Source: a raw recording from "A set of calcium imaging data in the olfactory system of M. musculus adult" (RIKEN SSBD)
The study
In vivo two-photon GCaMP imaging at several levels of the adult mouse olfactory system, comparing activity during nasal airflow and during odors at several dilutions. This is one recording of many, not chosen for what it shows, and may be uneventful.

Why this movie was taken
It is a blank (no odor, inferred from the file name) in a concentration series with benzaldehyde and valeraldehyde mixtures. The mouse is tracheotomized, with artificial sniffing, one cycle per 0.6 s (inferred). GCaMP3 reports calcium in olfactory bulb mitral/tufted cells (dendrites in glomeruli, inferred). Both panels show the same 509 x 24 µm strip, 0.66 µm per pixel. Top: fluorescence in gray, fixed contrast, lightly smoothed. Bottom: dF/F against the mean of 31-36 s, 4 µm blur, offset not subtracted; black no change, red +30%, yellow +80%, white +150% or more, blue -25%, cyan -50%. There are 377 frames, 0.106 s apart, each the mean of 3 scans, from 30.7 to 70.6 s of a 71 s recording. Stimulus times are unknown; no breathing trace is supplied. Motion and bleaching are uncorrected, so drift, focus change or bleaching can alter dF/F.

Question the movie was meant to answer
Without odor, does the signal in this strip change over time, and if so where and when?

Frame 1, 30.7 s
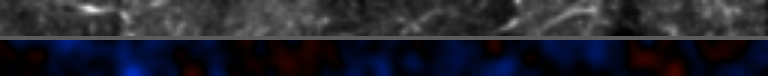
The strip crosses the input layer of the olfactory bulb, where mitral and tufted cells push their apical dendrites into glomeruli. Each glomerulus normally collects axons from sensory neurons sharing one odorant receptor. Their glutamate depolarizes the dendritic tufts, calcium enters, and GCaMP3 brightens, while periglomerular and short-axon cells restrain the response. Odor is not the only drive: in other work, airflow alone excites many sensory neurons, probably through their mechanical sensitivity, and couples bulb activity to sniffing. With the trachea bypassed, the pump, not the animal's breathing, sets nasal airflow. This presumed blank therefore tests what the bulb does with airflow and its own spontaneous activity, against which benzaldehyde and valeraldehyde responses can be judged.

At present the dendrites are near their resting calcium level. Fine-textured neuropil, probably glomerular tufts, fills much of the strip, crossed by a few brighter, thin processes that look like dendrites; the dark gaps may be vessels or unlabelled cells. The dF/F map holds only weak, scattered patches slightly above and below baseline, with no whole glomerulus-sized domain strongly active. Because the reference period begins just after this frame, near-zero values are expected, and such small patches could be shot noise or slight movement as easily as sniff-phase calcium.

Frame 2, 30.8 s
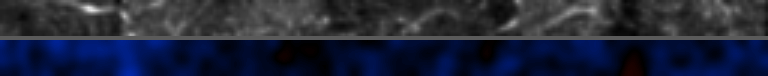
No glomerulus has become active; instead, the signal along most of the strip drops further below the reference level within one 0.1 s step. The two ends lose about 3-8 percentage points, the middle and the textured neuropil only 1-4, and the dark gap near the branching dendrites hardly changes. The weak positive patches of the previous frame have mostly vanished, which favours noise or slight movement over sustained dendritic calcium in those spots.

A small fall of this size could be dendritic calcium declining after a sniff. GCaMP3 is slow but not too slow for it: in heart muscle cells its signals decayed in roughly 0.22-0.25 s (PMC4630588), so a few percent can be lost in 0.1 s when input pauses. Glomeruli with different receptors could still fall together if one breath of air drives them all. A small focus shift or a frame-wide brightness fluctuation would look similar, although the bright processes stay in place and the uneven size of the fall fits a purely frame-wide change poorly. An airflow origin predicts a return about every six frames, at the 0.6 s sniff cycle.

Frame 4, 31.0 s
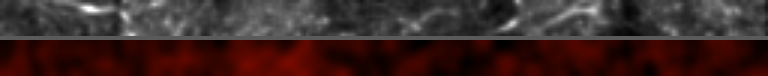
The mitral/tufted dendrites still show no sustained glomerular response. Instead, nearly the whole strip swings back from slightly below reference to about 4-11% above it within 0.2 s. The middle, the textured neuropil and the branching dendrites recover first while both ends still lag by about one frame, and then nearly everything is weakly positive, including, more weakly, the dim gaps. A purely frame-wide brightness change would lift all parts at once, so the staggered rise favours either sniff-driven input reaching glomeruli at slightly different times or an uneven focus shift. Out-of-focus neuropil could carry some calcium signal into the gaps.

The rise is strongest, about 11%, in a patch of fine-textured neuropil roughly 50 µm wide, plausible for part of a glomerular tuft. GCaMP3 can brighten this quickly, so airflow-driven sensory input could explain the increase, but one rise cannot establish it. A pump-driven cause predicts recurrence at 0.6 s, while a heartbeat-driven shift would probably follow a different rhythm.

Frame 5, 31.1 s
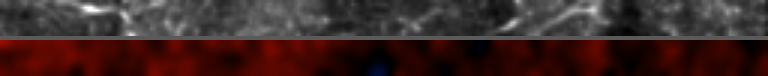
The dendrites are still near rest, but their signal no longer moves as one. The neuropil beyond the bright process, toward the near end of the strip, rises from about +6% to +11% and so peaks later than the rest, while the middle, just past the textured patch that led before, is already slipping back to about +3% with one small spot below baseline. The other half stays weakly positive and mottled.

A purely frame-wide brightness fluctuation would not raise one region while lowering another, so that explanation is weakened for this step. A delay between regions is what airflow-driven input would give if glomeruli respond at different points of a sniff, and GCaMP3 could show a small rise in 0.1 s. The positive area spans well over 100 µm and includes dim areas, so it is too wide for one glomerulus and probably covers several. In odor trials of this same strip, the neuropil on either side of the bright process responds separately, which puts a glomerular border close to it. An uneven focus shift remains possible on this single step. The earlier patch remains nearly as strong but no longer stands out.

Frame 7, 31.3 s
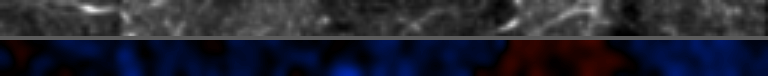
One glomerulus-sized domain now separates from its neighbours, the first plausible local calcium signal in this strip. The neuropil around the bright branching dendrites, roughly 70 µm wide and lying between two dark gaps, rises to about +9% at 31.2 s while the rest slips toward baseline. By 31.3 s it has weakened to about +4% but stays positive, while almost everything else is 2-6% below reference. Its edges follow the dark gaps, as expected if the mitral/tufted tufts of one glomerulus share a receptor input; in odor trials of the same strip this domain also responds as a unit. Airflow-driven or spontaneous sensory input could probably produce such a small rise without odor.

The domain therefore peaks about one frame after its neighbours, as a glomerulus with a slightly later or longer sniff response would. The surrounding fall is not too quick for GCaMP3, since only a small part of its range is involved. Movement could also favour this dendrite-rich region, so one late peak is weak evidence that the delay is a fixed property of this glomerulus rather than a single variable sniff.

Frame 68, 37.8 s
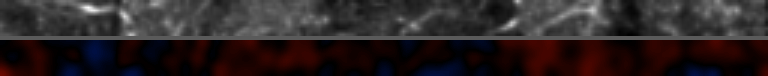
The mitral/tufted dendrites follow the artificial sniff: over these 6.5 s the whole strip rises and falls in every cycle, 0.60 s apart, with region averages swinging about 5-7% either side of the mean. The cycle in these frames peaks near 37.1 s, reaches its trough at 37.4 s and peaks again at 37.7 s. No glomerulus holds a lasting response, as expected if no odor arrived, and the bright processes keep their places and brightness, so neither strong bleaching nor lasting drift is evident.

So regular a rhythm points to the pump, not the heart. Most of it is probably calcium rather than brain movement: in odor trials of this same strip, glomeruli silenced after the odor lose the rhythm while their neighbours keep it in the same frames, which neither movement nor laser fluctuation would readily do. A fall over 0.2-0.3 s is within GCaMP3's reach for changes this small. Airflow alone is known to lock sensory neurons and mitral/tufted cells to sniffing, partly through mechanosensation (PMC7378796).

The branching-dendrite domain again falls slightly late at 37.3 s, but together with neuropil beyond the dark gap. Lateness is thus not unique to one glomerulus.

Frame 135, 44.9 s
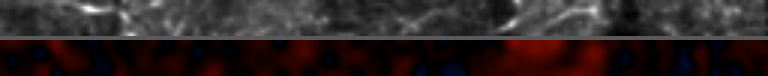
The mitral/tufted dendrites keep almost the same overall calcium level seven seconds later and continue to follow the 0.60 s sniff without a missed cycle. The bright processes hold their place and brightness, so nothing odor-like has arrived and bleaching is not obvious. Within the latest cycle, nearly the whole strip sinks 7-10% below reference at 44.5-44.6 s and is broadly positive by 44.8 s, an ordinary sniff trough and recovery.

The branching-dendrite domain now stands out again, about 70 µm wide and bounded by the dark gaps, averaging nearly +10% and reaching about +15% in places just after the shared rise, as it did at 31.2 s. This supports a separately driven glomerulus whose sniff response is sometimes larger or later than its neighbours'. At 44.3 s, however, it was near or below baseline while neuropil beside the bright process was positive, with a sharp edge at that process. Airflow input varying between glomeruli and from sniff to sniff would explain this. Uneven focus shifts are less likely where the change stops at a glomerular border, though they cannot be excluded.

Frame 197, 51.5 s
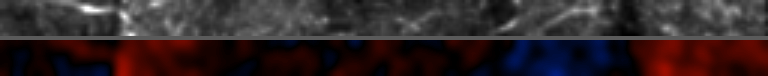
Separate glomerulus-sized regions now move differently within the shared sniff rhythm, as expected if mitral/tufted tufts with different receptor inputs follow airflow with their own strengths or phases. Two regions stand out: roughly 60 µm of neuropil beginning sharply at the bright process, and the neuropil past the far dark gap, whose stretch nearest the gap has run a few percent above reference since about 47 s. At 50.9 s they average about +10% and +10-15%, stay up at 51.0 s while the middle falls, dip at 51.2 s and lead the recovery by 51.4 s, while the textured neuropil runs slightly low. Their return on successive cycles, with the edge at the bright process, strengthens the case for local calcium.

The branching-dendrite domain does the opposite of 44.9 s: it is still about 5% below reference as its neighbours recover, and its sniff response is weak in this cycle. It may be receiving less airflow drive or more local inhibition. The flanks' fall of 12-15 percentage points in 0.2 s is ordinary for this rhythm and needs no movement to explain it, although some pump-driven focus change may add to it. Nothing suggests an odor response.

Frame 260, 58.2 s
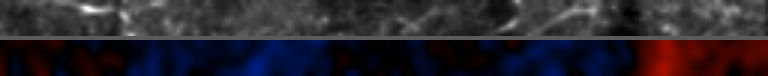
The neuropil past the far dark gap now sits above its neighbours throughout the sniff cycle, making it the most raised region in the strip. At 57.5 s it averages about +12%, with a core roughly 20 µm wide near +20% around a bright structure beside the gap. It falls to about baseline by 57.8-57.9 s, when most of the strip is 5-11% below reference, and returns to the same level by 58.1 s, keeping the 0.60 s sniff rhythm.

The opposite change has developed in the textured neuropil: since about 55.5 s this stretch has dropped to about 7% below reference on average while still following each sniff. One region rising as another sinks, with the rhythm kept in both, suggests that sustained drive or local inhibition differs between glomeruli and adds to the shared airflow input. Bleaching explains a rise poorly, and a whole-field focus change would have to affect neighbouring domains in opposite directions.

The neuropil beside the bright process no longer shares the elevation, staying near or below baseline, so its earlier prominence was not sustained. The branching-dendrite domain rose briefly at 55.7 s but mostly remains low. With no stimulus time, none of these differences identifies an odor response.

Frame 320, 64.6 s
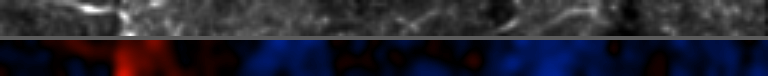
Several glomeruli pulse together once in this interval, and then activity settles into a new pattern. The textured neuropil, depressed since about 55.5 s, jumps within two frames from 13% below reference to 12% above it at 61.6 s. The middle and the branching-dendrite domain rise with it by about 15 percentage points, while the far end beyond the bright process stays below baseline. The pulse is over by 61.9 s, about one sniff cycle. One unusually strong sniff, or a brief release from inhibition shared by neighbouring glomeruli, could cause it; its absence at the far end argues against a frame-wide brightness change.

Afterwards the neuropil beside the bright process stands above its neighbours over about 65 µm, averaging about +11% at 64.0 s and close to +20% at its edge, while the region past the far dark gap has lost its broad elevation. Drive or inhibition therefore seems to wax and wane separately in different glomeruli. Both still follow the 0.60 s sniff, with the usual trough at 64.3-64.4 s.

The branching-dendrite domain begins a decline of its own after about 62 s, reaching an average of about 9% below reference. Its edges follow the dark gaps, which favours reduced drive or inhibition in one glomerulus over bleaching; a local focus change remains possible.

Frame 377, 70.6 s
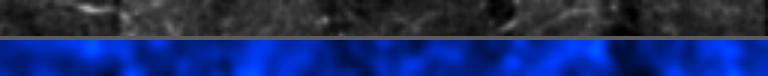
Two changes close the recording: one glomerulus sinks alone, and then the whole strip misses a sniff. The branching-dendrite domain keeps declining to about 25% below reference at 69.2 s, while its sniff-locked swing shrinks by roughly a third. Its neighbours keep their usual swing, and the neuropil beside the bright process stays raised. The loss ends at the dark gaps, the dendrites keep their pattern, and the domain climbs back to about -9% by 70.1 s. This favours a fall in dendritic calcium, probably from reduced drive or stronger local inhibition, over bleaching, which would not recover.

From 70.1 s everything declines for about half a second without the expected recovery, reaching 12-20% below reference; ordinary troughs average about 8%. The fall starts no faster than a normal sniff decline, but goes on longer. A missed or stopped pump cycle would do this, unmasking how much resting calcium depends on airflow; the depth resembles that of glomeruli silenced after odor in other trials of this strip. That is a guess: in rats, blocking the olfactory nerve did not reduce spontaneous bulb firing (PMC3166066). A simple frame-wide intensity loss fits poorly, because the branching-dendrite domain levels off while the rest still falls, but axial movement could contribute. No odor-like activation appears.

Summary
Mitral and tufted cells receive sensory input in glomeruli, where glutamate from receptor axons raises dendritic calcium and GCaMP3 brightens. Without odor, airflow can still drive them. Here essentially the whole strip follows the artificial sniff: each region rises and falls every 0.60 s, typically 4-8% either side of its own mean, from 30.7 s until the rhythm fails at 70.1 s. Regions differ slightly in timing; the far end beyond the bright process peaks about 0.04 s after its neighbour.

Slower changes ride on this rhythm and respect glomerulus-sized borders. The neuropil past the far gap is raised around 47-54 s and again near 57-58 s. The textured neuropil sinks from about 55.5 s, is interrupted by a one-cycle pulse at 61.5-61.8 s shared with the middle and the branching-dendrite domain, and stays low afterward. The neuropil beside the bright process is raised from about 62 s. The branching-dendrite domain runs lower from about 48 s, then declines from 62 s to about -25% at 69.2 s and partly recovers by 70.1 s. Finally the whole strip falls for half a second.

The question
Yes, the signal changes without odor. The fast change is a sniff-locked oscillation throughout the strip; the slower changes are local, at the places and times given above. No large, sustained, odor-like response was seen: in strong-odor trials of the same strip, some domains rise by 60-90%.

The rhythm is probably mostly calcium. Sideways movement at the sniff rate is below 0.1 µm, and in odor trials of this strip the glomeruli silenced after the odor lose the rhythm while neighbours keep it in the same frames. The falls are within reach of GCaMP3, whose signals decayed in about 0.22-0.25 s in heart muscle cells (PMC4630588). Axial movement was not measured and may add to the signal. The slow local changes are less certain, but borders at glomerular edges, opposite signs in neighbouring regions and recovery make bleaching unlikely as their main cause.

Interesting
First, airflow alone appears to drive nearly every glomerulus in the strip, with small differences in timing. Sniff-locking without odor is known in sensory neurons and mitral/tufted cells (PMC7378796), although another study with artificial inhalation found clean-air responses in fewer than 10% of cells (PMC6597857). My confidence is fairly high for sniff-locking and low for what sets the delays. Recording pump pressure, changing the sniff rate or blocking the nostril would test it.

Second, single glomeruli drift up or down over seconds while still following the sniff, most strikingly the branching-dendrite domain after 62 s, whose sniff response shrinks as its level falls. Local inhibition or changing sensory drive could cause this. My confidence is moderate that it is neural; a calcium-insensitive fluorophore imaged alongside, and repeated blank trials, would test it.

Third, the final fall starts at the same rate as an ordinary sniff decline but does not turn around, ending 12-20% below reference. A stopped pump would explain it and would mean that airflow sustains part of the resting calcium. My confidence is low without a pump record; in rats, blocking the olfactory nerve left spontaneous bulb firing unchanged (PMC3166066). Switching airflow off deliberately would settle it.

